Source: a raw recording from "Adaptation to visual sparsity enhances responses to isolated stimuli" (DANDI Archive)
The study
The authors image genetically targeted neurons of the motion-vision pathways in the optic lobe of living, head-fixed Drosophila viewing light and dark patterns. They ask whether and how these neurons adapt to stimulus sparsity, that is, whether contrast changes are rare and isolated or dense.

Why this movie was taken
It is one of many recordings, from different flies, made to measure signals in ON (brightening) and OFF (darkening) pathways; it was not chosen for what it shows. Female, 2-7 days old, genotype w-/+; GACh3.0/+; R19F01/+. Mi1 neurons (ON-pathway medulla cells) express GRAB-ACh3.0, brighter with more extracellular acetylcholine at the cells. Top: fluorescence, fixed contrast. Bottom: difference from each pixel's median in this clip (grey none, white brighter, black dimmer). One plane, 930 nm excitation; first minute (0-59.62 s) of 15 min; 156 frames, each averaging 5 raw frames at 13 frames/s (about 0.38 s; the file also carries a conflicting rate of 3). Stimulus identity and times, and scale, are not recorded. Background is subtracted and images smoothed, the bottom more strongly; motion and bleaching are uncorrected by the clip makers. Speckle is photon noise; paired black and white edges may be motion; faint stripes may be stray stimulus light.

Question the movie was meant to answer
Does the acetylcholine signal at Mi1 neurons change during visual stimulation, and if so where, when and in which direction?

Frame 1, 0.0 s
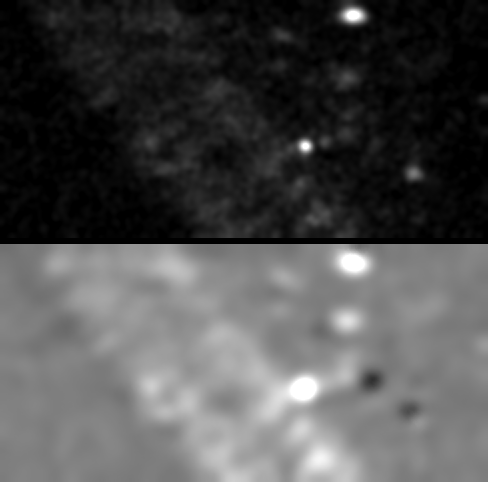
Mi1 neurons are repeated across the medulla, about one per visual column. Known work places them in the ON pathway: photoreceptors drive L1, whose glutamate inhibits Mi1 through a chloride channel, so brightening, which silences L1, relieves Mi1 and excites it. Mi1 then releases acetylcholine onto the dendrites of T4, the ON direction-selective cells. GRAB-ACh3.0, a muscarinic-receptor-based sensor on the Mi1 membrane, reports transmitter outside the cell, which could come from Mi1 itself or from cholinergic neighbours such as L3 and L5. The experiment asks whether this release follows contrast changes and whether it depends on how sparse they are.

At this moment the sensor-bearing Mi1 arbors form a dim, broad, patchy oblique band, consistent with neuropil cut in one plane, with a few compact, much brighter spots along one flank, probably neurites, cell-body pieces or autofluorescent bodies. Much of the band, and especially two of those spots, lies above its one-minute median, while two small spots beyond the flank lie below theirs. Acetylcholine could be transiently high, but unbleached sensor or a slightly different tissue position would also do this, and the opposite-signed compact spots favour some displacement. One frame cannot show release.

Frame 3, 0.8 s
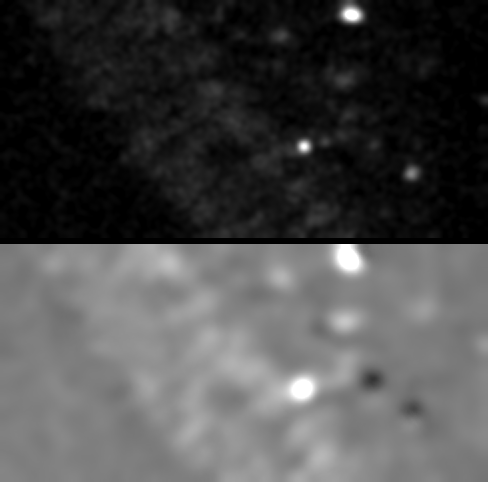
The Mi1 arbors lose part of a large starting signal within the first 0.8 s, so acetylcholine around them may be falling. The lower half of the band drops from about 70% to about 35% above its median, across its outer edge, inner part and lowest end alike, while the upper half falls only from about 40% to 30%. Cholinesterase clears acetylcholine quickly, but GRAB-ACh3.0 took 0.9-3.7 s to switch off in brain slices (PMC9363114), so a decline lasting a second or more could still be the tail of one release. The laser switching on could have triggered it, because flies may see it. In other flies with this sensor the arbors also start raised and fall, whereas glutamate-sensor signal on Mi1 in another fly does not, so a chance tissue position is unlikely to be the whole cause.

The compact spots stay bright, arguing against a uniform loss of excitation, though fast bleaching of arbor sensor remains possible. The tissue also shifts slightly, and the lasting dark spots show it sits off its usual position, so movement may shape individual patches. No stimulus response can be assigned yet.

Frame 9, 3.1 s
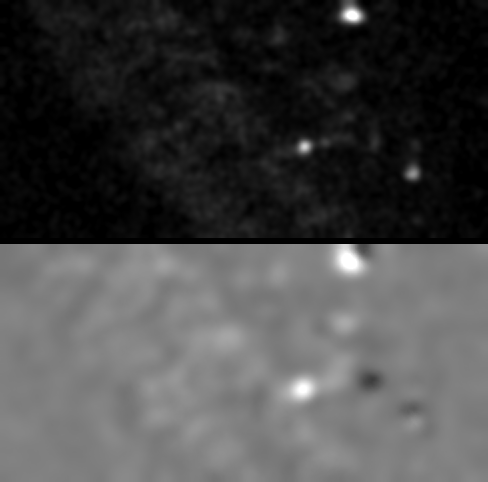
The sensor signal around the Mi1 arbors keeps sinking across the whole band, gradually and without a distinct step, from about a third above its one-minute median to within about 10% of it by 3.1 s. A patch in the inner part of the band, toward the compact spots, stays slightly raised. Acetylcholine returning to rest after a response to laser or screen onset could do this, because the sensor took 0.9-3.7 s to switch off in slices (PMC9363114). Falling tonic acetylcholine and bleaching are also possible. Other flies with this sensor decay over the same few seconds, so slow drift out of the plane is not needed to explain the arbors, although it may add to the fall here.

The compact spots do move and change: the lower bright spot and the fainter one between the two bright spots lose excess signal, the upper spot has a dark edge, the outermost spot shows paired dark and bright edges, and a thin process, probably a neurite, becomes clearer beside the lower spot. No Mi1 column shows a separate rise in these two seconds that would suggest an ON response.

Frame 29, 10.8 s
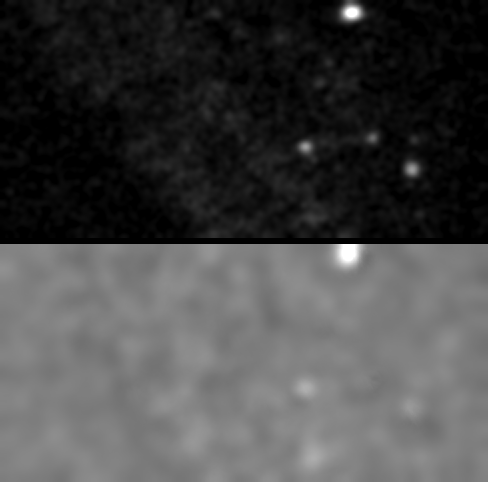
Acetylcholine around the Mi1 arbors now rises and falls rhythmically, as expected if repeated brightening of the visual field excites the ON pathway. The whole band brightens for about one frame at 4.2, 6.2, 8.1 and 10.0 s, roughly every 2 s, by about 20-35% in the lower half and less in the upper half, and is close to its median in between. In other flies with this sensor the arbors brighten within about a frame of the same moments, so the rises are locked to the recording protocol, almost certainly the visual stimulus. In a fly with a glutamate sensor on Mi1, glutamate instead falls near these times and peaks about 1 s later. That antiphase fits L1, whose glutamate drops when light increases, releasing Mi1 from inhibition.

The tissue meanwhile settles: the lower bright spot loses its excess as a small spot appears at the far end of the thin process, which fits a neurite tilting or sliding through the plane. This drift is slow, and the compact spots do not brighten or jump with each rise, so movement does not explain the rhythm. A separate brightening at the lowest end at 6.9 s follows a tissue jump and is less certain.

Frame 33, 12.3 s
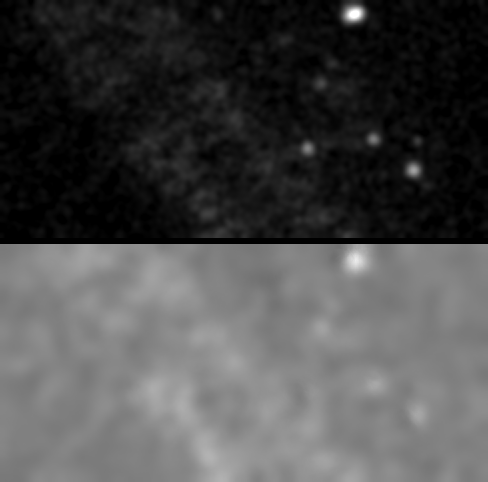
The Mi1 arbors show another acetylcholine rise, continuing the roughly 2 s rhythm. They stay near their median until 11.5 s. At 11.9 s a compact patch in the inner band brightens, with a fainter streak along the band, probably the leading part of the response. By 12.3 s the signal covers the whole band, about 25-35% above median in the lower half, strongest along its outer edge and lowest end, and about 20% in the upper half.

Release across many columns at once fits a brightening that reaches most of the imaged visual field. The uneven pattern probably reflects where Mi1 arbors and release sites are dense. The source could be Mi1 or its cholinergic neighbours, such as L5. Other flies brighten within about a frame of this moment, which chance movement in one fly would not produce.

The tissue does shift by less than one original pixel, away from the outer edge, which should dim that edge rather than brighten it. Stimulus-locked release is therefore the likely cause, although the stimulus itself is not recorded.

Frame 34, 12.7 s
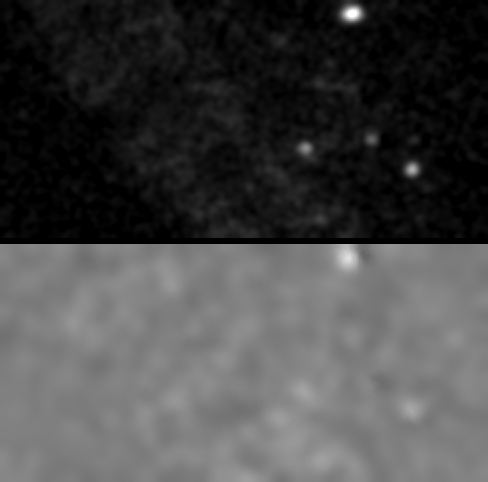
Acetylcholine around the Mi1 arbors falls back quickly after the rise. By 12.7 s the streak along the outer edge is gone and most of the band is close to its median, with about 5-10% excess left in the lower half, most at its lower inner end. Cholinesterase clears released acetylcholine fast, so the transmitter signal ends soon after the drive does. The loss is quicker than the sensor's 0.9-3.7 s switch-off in brain slices (PMC9363114), but the same sensor also falls within about one or two frames in other flies at matching times, so in this tissue a fast fall does not count against release.

The compact spots shift slightly back toward the band's outer edge, and the small spot between the upper and lower bright ones disappears, so some change of focus accompanies the fall and may sharpen it. Both the rise and the return keep to the 2 s rhythm, which favours visually driven release that ends between brightenings.

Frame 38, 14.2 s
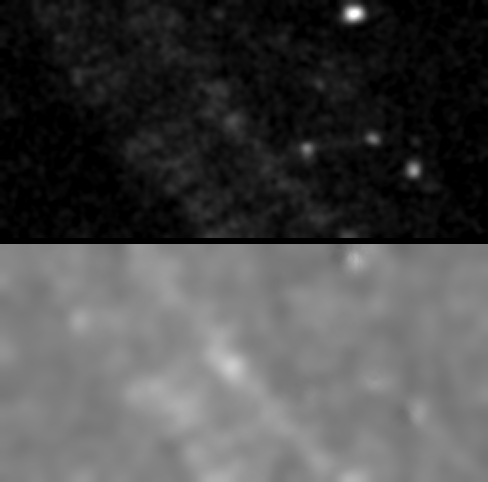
Acetylcholine around the Mi1 arbors rises again on the 2 s rhythm, now in a pattern that follows the neuropil's layering. An elongated inner patch appears weakly by 13.5 s, persists at 13.8 s and brightens sharply by 14.2 s, when its signal extends as a thin strip along the inner side of the band. A broader, patchy strip rises near the outer edge of the lower half, with a less raised gap between them. The lower half as a whole reaches about 25-40% above median. Mi1 takes input in layers M1 and M5 and gives output in M9/10 (PMC6845231), so the strips probably mark two of these layers, and the patch perhaps a group of columns or a thicker neurite.

The compact spots shift inward by only about half an original pixel, although the upper one loses some excess and a faint process joins two others, so focus may sharpen the strips. Other flies brighten at the same moment, which favours release driven by the stimulus, probably a brightening, over movement.

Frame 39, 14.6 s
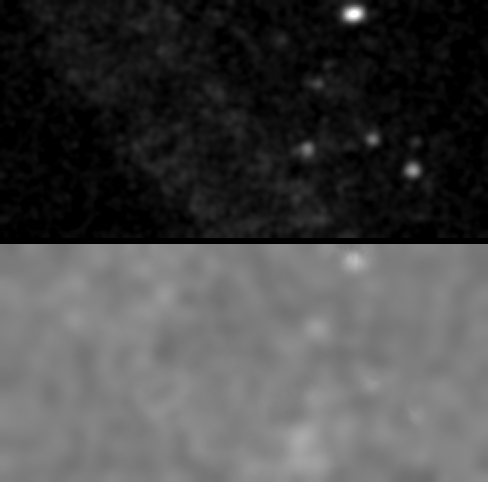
The acetylcholine signal around the Mi1 arbors falls within one frame. By 14.6 s the inner patch, its thin strip and the broader outer strip are back within about 10% of their medians, leaving mainly a diffuse patch at the lower inner end of the band. This fast return matches the earlier rises of the 2 s rhythm, and those in other flies with the same sensor. It is therefore what brief release and cholinesterase clearance look like here, even though the sensor can switch off more slowly in slices. The remaining lower patch may be the end of the response in those columns.

The thin process joining two compact spots disappears at the same time, while a small spot between the upper and lower bright ones strengthens, although the main spots barely shift sideways. Some small structures therefore probably cross the focal plane, and part of the sharp inner strip at 14.2 s could be arbor in better focus. Focus alone would not produce a rise shared across flies, so layer-specific detail is uncertain but the release itself is likely.

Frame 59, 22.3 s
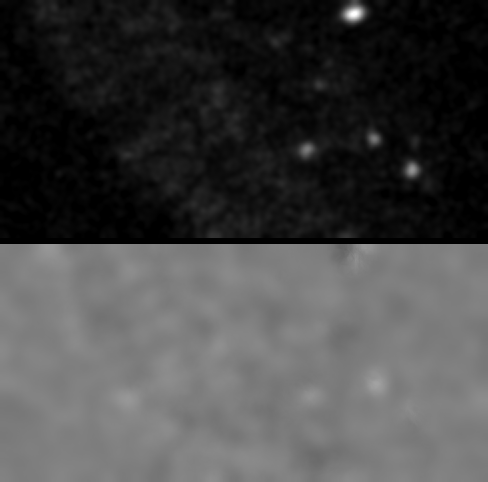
The Mi1 arbors give one more band-wide acetylcholine rise, and then the 2 s rhythm stops. At 16.2 s the lower half rises about 25-40% above median, with a weaker rise above, while the compact spots shift little; most of it is gone by 16.5 s. Other flies brighten at the same time. No band-wide rise follows near 18 s, so the brightening that drove all columns together has probably ended.

A weaker, local signal replaces it. The middle of the band is raised by roughly 10% from about 18.5 to 20.8 s, with an inner patch most evident at 18.5 and 19.6 s and a small site at the outer edge brightening intermittently. It is weaker at 21.2 s and near median by 22.3 s. Release confined to some columns would fit a stimulus covering only part of the visual field, and other flies also show local raised patches around 18-22 s. Denser arbor in focus could contribute, since the lower spot alternates around its median, but the patch appears with that spot in either state. This suggests, without proving, a change from widespread to local stimulation.

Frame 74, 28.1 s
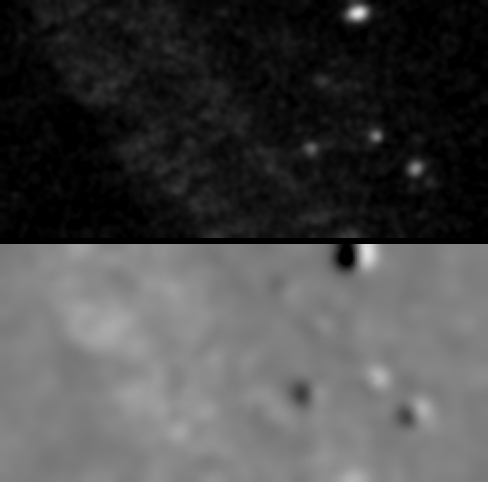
Acetylcholine probably rises around the upper and middle Mi1 arbors at 28.1 s, after several quiet seconds. From 22.3 to 27.7 s the band stays near its median apart from weak, changing patches. By 28.1 s a broad rise, up to about 40% above median, runs along the outer edge of the upper half and into mid-band, and is weakest at the lowest end. This partial pattern differs from the earlier rises, which covered the band at once, and suggests that only columns viewing part of the scene are driven. Other flies show a comparable rise beginning at the upper end of the band at about 27-28 s, so it is probably evoked by the stimulus.

Movement coincides here. From 26.9 s the compact spots slide inward, away from the band's outer edge, by about two original pixels, with strong paired edges, and the lower spot is dimmer than usual. Sliding inward should dim the outer edge rather than brighten it, so displacement is not a simple cause, though a tilt could alter the pattern. The fly may be moving in response to what it sees.

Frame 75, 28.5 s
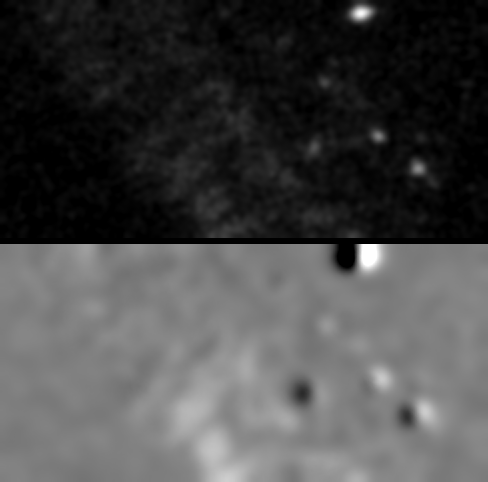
Acetylcholine signal moves along the medulla, from the upper Mi1 columns to the lower ones, within about 0.4 s. The upper half has returned to near its median by 28.5 s, while the lower half is now about 30-45% above median, most at its lowest end. Because neighbouring Mi1 columns view neighbouring points in space, a contrast edge or bar crossing the visual field would shift release in just this way. Several other flies, and the fly with a glutamate sensor on Mi1, show signal passing in the same direction along the band within about a second of this time, which supports a moving stimulus.

The compact spots move farther inward, to nearly four original pixels from their usual position, the lower one looks stretched, and its neighbour gains signal, so tilt probably distorts the pattern. Faint streaks across the band probably follow the Mi1 columns or reflect motion within the average. Movement in one fly could mimic such a shift, but would not repeat its timing and direction in others. Travelling release is the more likely reading.

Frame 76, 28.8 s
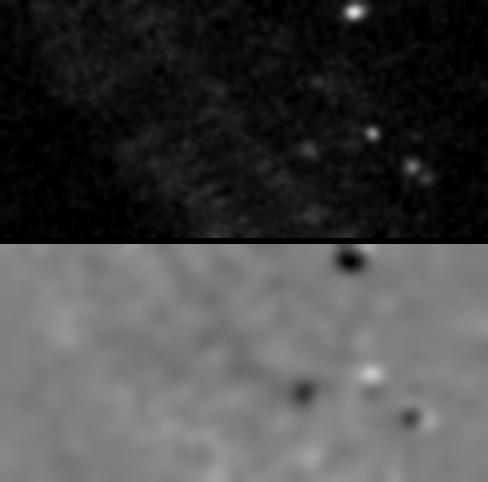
The acetylcholine signal leaves the lower Mi1 arbors, ending at the lowest part of the band. By 28.8 s the upper and middle columns are at or slightly below their medians, but the lowest end keeps about 13% excess, the remainder of the signal seen there 0.4 s earlier. A contrast edge that has swept past the last imaged columns would leave this order: upper columns first back to baseline, lower end last. Rapid cholinesterase clearance fits the speed, which is the same as after the earlier rises.

The compact spots meanwhile jump back toward the band's outer edge by about three original pixels, the largest shift so far. The upper and lower ones still leave strong deficits, the neighbour of the lower spot stays raised, and a small spot separates beside the outermost one, so the tissue probably remains tilted or axially displaced. This jump may exaggerate how fully the signal is lost. It does not easily explain the ordered passage from upper to lower columns, which other flies share.

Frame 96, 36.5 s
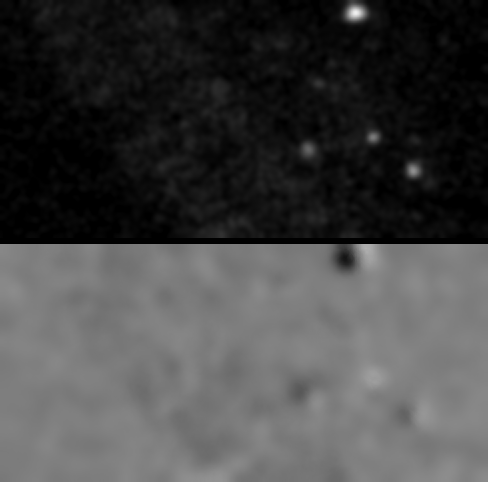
Acetylcholine around the Mi1 arbors shows no rise over these eight seconds and instead settles lower. The band stays near its median until about 31 s, then dips by roughly 5-15% from about 32 s to 36.5 s, most in the lower half and less in the upper half. Lower tonic release would fit, for example if the screen is dark or unchanging, and other flies with this sensor also sag over parts of these seconds. Bleaching or less arbor in focus could add to it.

The tissue largely recovers from its tilt or axial displacement by 32.7 s: the lower spot regains its signal while its neighbour loses its excess, but the upper spot keeps a varying deficit. By 36.5 s the upper, lower and outermost spots all have dark edges toward the band and bright edges away from it, so the tissue has again slid inward, by about one original pixel. No arbor rise accompanies this slide. Inward sliding by itself therefore does not brighten the arbors, which supports release as the main cause of the rises at 28.1 and 28.5 s.

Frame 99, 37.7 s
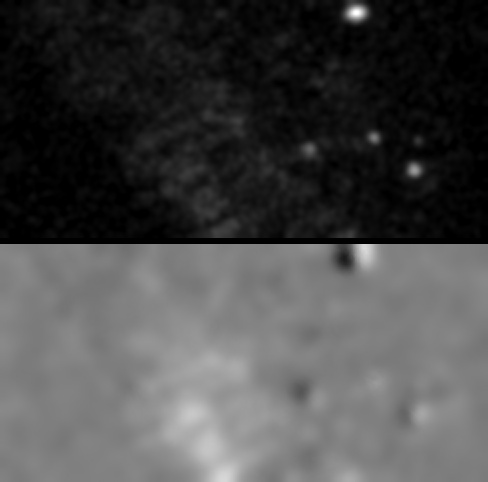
Acetylcholine around the lower Mi1 arbors rises sharply, beginning at the lowest columns. The lower half goes from about 10% below median at 36.5 s to about 5% below at 36.9 s. A compact patch then brightens by about 30-35% at its lowest end at 37.3 s, when the upper and outermost spots are back near their usual position. By 37.7 s the signal, now 30-50% above median, extends up the outer edge and into the mid-band, while the upper half barely changes. A contrast edge reaching the lowest columns first and then their neighbours would fit, moving along the band in the opposite direction to the shift at 28.1-28.5 s. Mi1 or other cholinergic cells could be the source.

The tissue slides inward again at 37.7 s, but the upper, lower and outermost spots look much as they did at 36.5 s, when the lower arbors were dim. In-plane position therefore cannot explain the rise, and its first step at 37.3 s comes with the spots close to their resting place. A small spot and a faint process do appear among the compact spots, so axial movement may contribute to the pattern.

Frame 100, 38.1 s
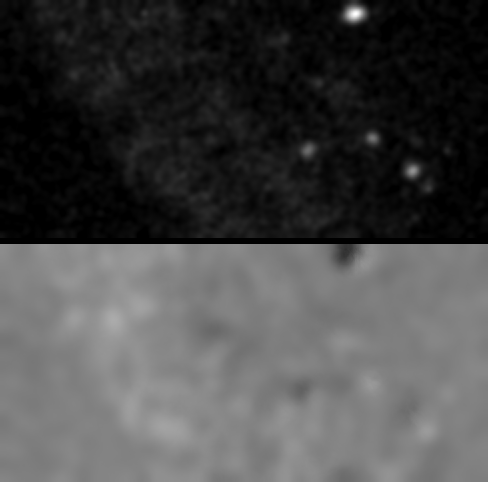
The acetylcholine signal moves on to the upper Mi1 columns, as a contrast edge travelling up the band would make it do. By 38.1 s several patches along the outer edge of the upper half are raised, by about 15-30%, where nothing was raised 0.4 s earlier. The lower columns are declining: the lowest end falls from about 50% to 10%, the inner lower band to about 5%, but the lower outer edge still holds more than half of its excess. The response therefore leaves a decaying tail behind its front, as cholinesterase clearance and sensor unbinding predict.

The order from lowest columns at 37.3 s, through mid-band at 37.7 s, to upper columns at 38.1 s is the reverse of that from 28.1 to 28.5 s, which suggests that a moving pattern has changed direction.

The compact spots move slightly back toward the band; a small spot and the faint process vanish, and the upper spot loses its bright edge. Tilt or axial movement may modify which arbors are brightest. A one-way advance over three frames is harder to explain by focus than by travelling release.

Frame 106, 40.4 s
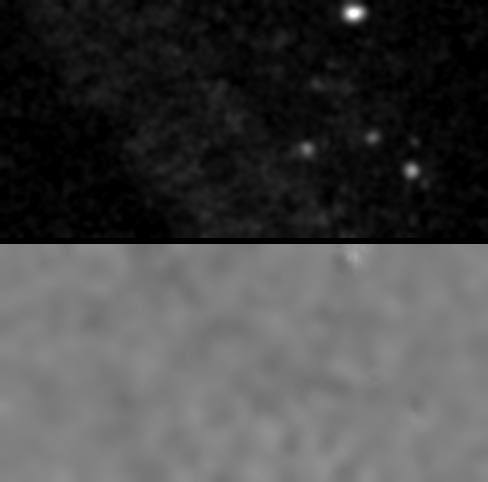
Acetylcholine around the Mi1 arbors decays to a quiet baseline after the travelling rise. At 38.5 s the band still carries about 5-10% excess, including a remnant of the upper outer-edge patches, and most of it is gone by 38.8 s; weak patches at the lower inner end fade by 39.2 s. This short tail follows the decline expected when release has passed through the imaged columns and cholinesterase clears what remains. In several other flies, including the one with a glutamate sensor, signal also passes from lower to upper columns between about 38.5 and 40 s, so the same stimulus probably drives them, reaching each fly's imaged columns at slightly different times.

The tissue settles over the same two seconds: the lower spot recovers, while the upper one fluctuates before rising slightly above median by 40.4 s. A small lower-edge patch at 39.6 s lies beside a dark one and is gone by 40.0 s, so shifted arbor or noise explains it better than release. Tonic acetylcholine may still be present, since a difference from median cannot show a steady level.

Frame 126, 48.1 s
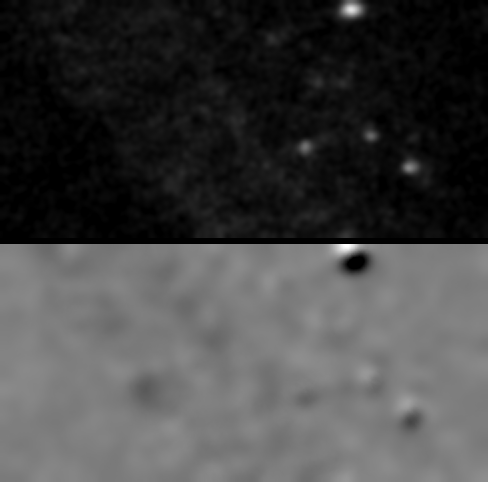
Acetylcholine signal again travels along the Mi1 arbors from the lowest columns to the upper ones, after a slow sag. From about 42.3 to 45.4 s the lower half lies roughly 10-20% below median. At 45.8 s its lowest end jumps to about 45% above median; at 46.2 s the excess is in the middle of the band, up to about 30%, and at 46.5 s in the upper half, up to about 25%. By 46.9 s it is gone. An edge crossing neighbouring points in the visual field would drive Mi1 columns in this order, the same as at 37.3-38.1 s. Several other flies show signal moving the same way within about two seconds of this time.

Movement is a poor explanation here. When the lowest columns brighten at 45.8 s and the middle ones at 46.2 s, the compact spots barely move; the abrupt displacement toward the band's upper end comes at 46.9 s, after the signal has passed. That shift persists to 48.1 s, when a compact deficit marks the outer edge of the lower half, which displaced arbor or falling tonic acetylcholine could cause.

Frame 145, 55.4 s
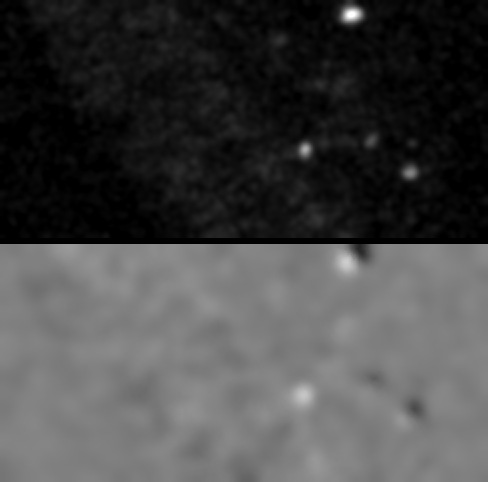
Acetylcholine around the Mi1 arbors stays low for most of these seven seconds, then returns to baseline. The outer edge of the lower half is about 20-25% below median at most times from 48.8 to 53.1 s, while the inner and lowest parts dip by roughly 5-20% and the upper half by about 5-15%. The deficit shrinks from about 53.8 s, and by 55.4 s most of the band is near its median, with the uppermost columns slightly raised. Other flies with this sensor also sag in parts of this period, so lower tonic acetylcholine during a dark or unchanging scene is plausible. The recovery argues against bleaching as the only cause.

The tissue also changes position. By 49.2 s the lower spot brightens while its neighbour at the far end of the thin process dims, and both hold to 55.4 s; the upper and outermost spots slide toward the band's outer edge. This resembles the position during the first second, yet the band is not raised. Position alone therefore probably does not explain that early excess; an onset response, bleaching or falling tonic acetylcholine probably contributed.

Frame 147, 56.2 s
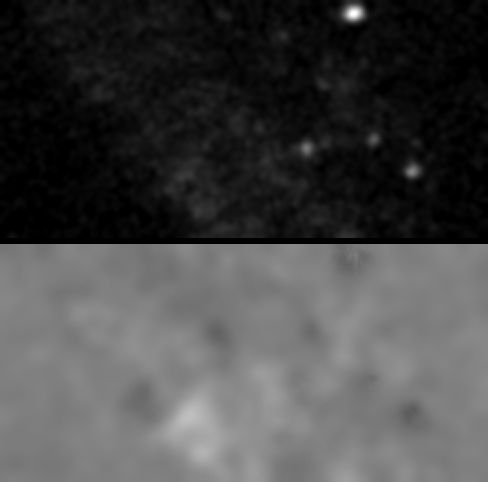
Acetylcholine signal now passes down the Mi1 arbors, from upper and middle columns to lower ones. At 55.8 s a streaky rise of about 15-30% runs from the upper outer part into mid-band, while the lowest end is still below median. By 56.2 s the upper half has fallen below median and a compact patch stands out at the outer edge of the lower half, about 40% above median at its strongest level, with fainter patches farther inward. Sequential release in neighbouring columns, as under a moving contrast edge, would produce this order, and it is the direction seen at 28.1-28.5 s. Several other flies, and the one with a glutamate sensor on Mi1, show signal passing the same way within about a second.

The tissue moves by about one original pixel, back toward its usual position: the upper spot loses its paired edges and the lower spot fades to near its median. Arbors returning to their usual place should return to their median rather than exceed it. A dark area just outside the patch leaves room for some local distortion, but release is the likelier cause.

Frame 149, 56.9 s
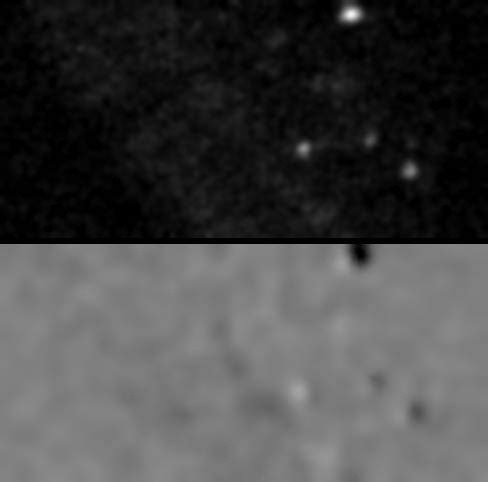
The acetylcholine signal reaches the lowest Mi1 columns and then leaves the imaged band. At 56.5 s the compact patch at the outer edge is back near its median, but the lowest end has risen further, to about 30% above median, while the upper and middle columns lie at or below theirs. By 56.9 s that too is gone and the band is slightly below median. The peak has thus moved from upper and middle columns at 55.8 s, through the lower half at 56.2 s, to the lowest end at 56.5 s. A contrast edge sweeping over neighbouring columns gives this sequence, and each group's quick return resembles the earlier rises, consistent with fast clearance by cholinesterase.

The upper and outermost spots meanwhile shift toward the band's outer edge, the lower spot is somewhat raised by 56.9 s, and the thin process running to its neighbour becomes clearer. Tilt or axial movement may therefore alter the brightness of individual patches. An ordered advance in one direction is better explained by travelling release than by a slight return shift.

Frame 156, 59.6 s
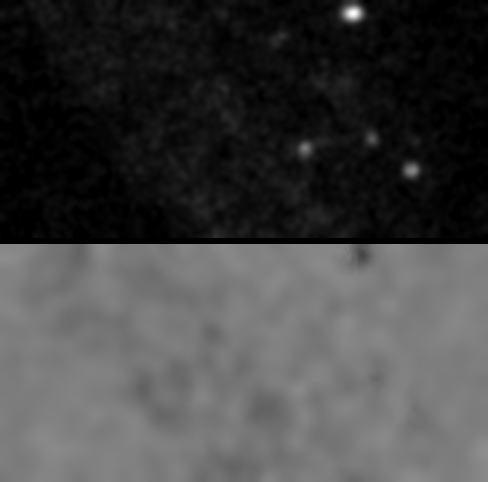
Acetylcholine around the Mi1 arbors shows no rise as the minute ends, and the signal is low. From 57.3 s the lower half lies about 10-20% below median and the upper half about 10% below, much as in the other quiet stretches between travelling rises. By 59.6 s shallow deficits lie at the lower outer edge and farther inward near the lower spot. Lower tonic acetylcholine between stimuli, sensor bleaching or a small axial offset could each contribute, while the tissue is close to its usual position sideways.

Across the minute the Mi1 arbors gave two kinds of response. Seven brief rises, about 2 s apart from 4.2 to 16.2 s, brightened nearly the whole band together. Later rises near 28, 37.7, 46 and 56 s travelled along it, down the band first, up it twice and then down again. Other flies brighten at matching times, with glutamate falling near the early rises in a fly imaged for that transmitter, so visually driven release is the best explanation. The stimulus is not recorded, so an ON response is strongly suggested rather than proven, and movement alters the details.

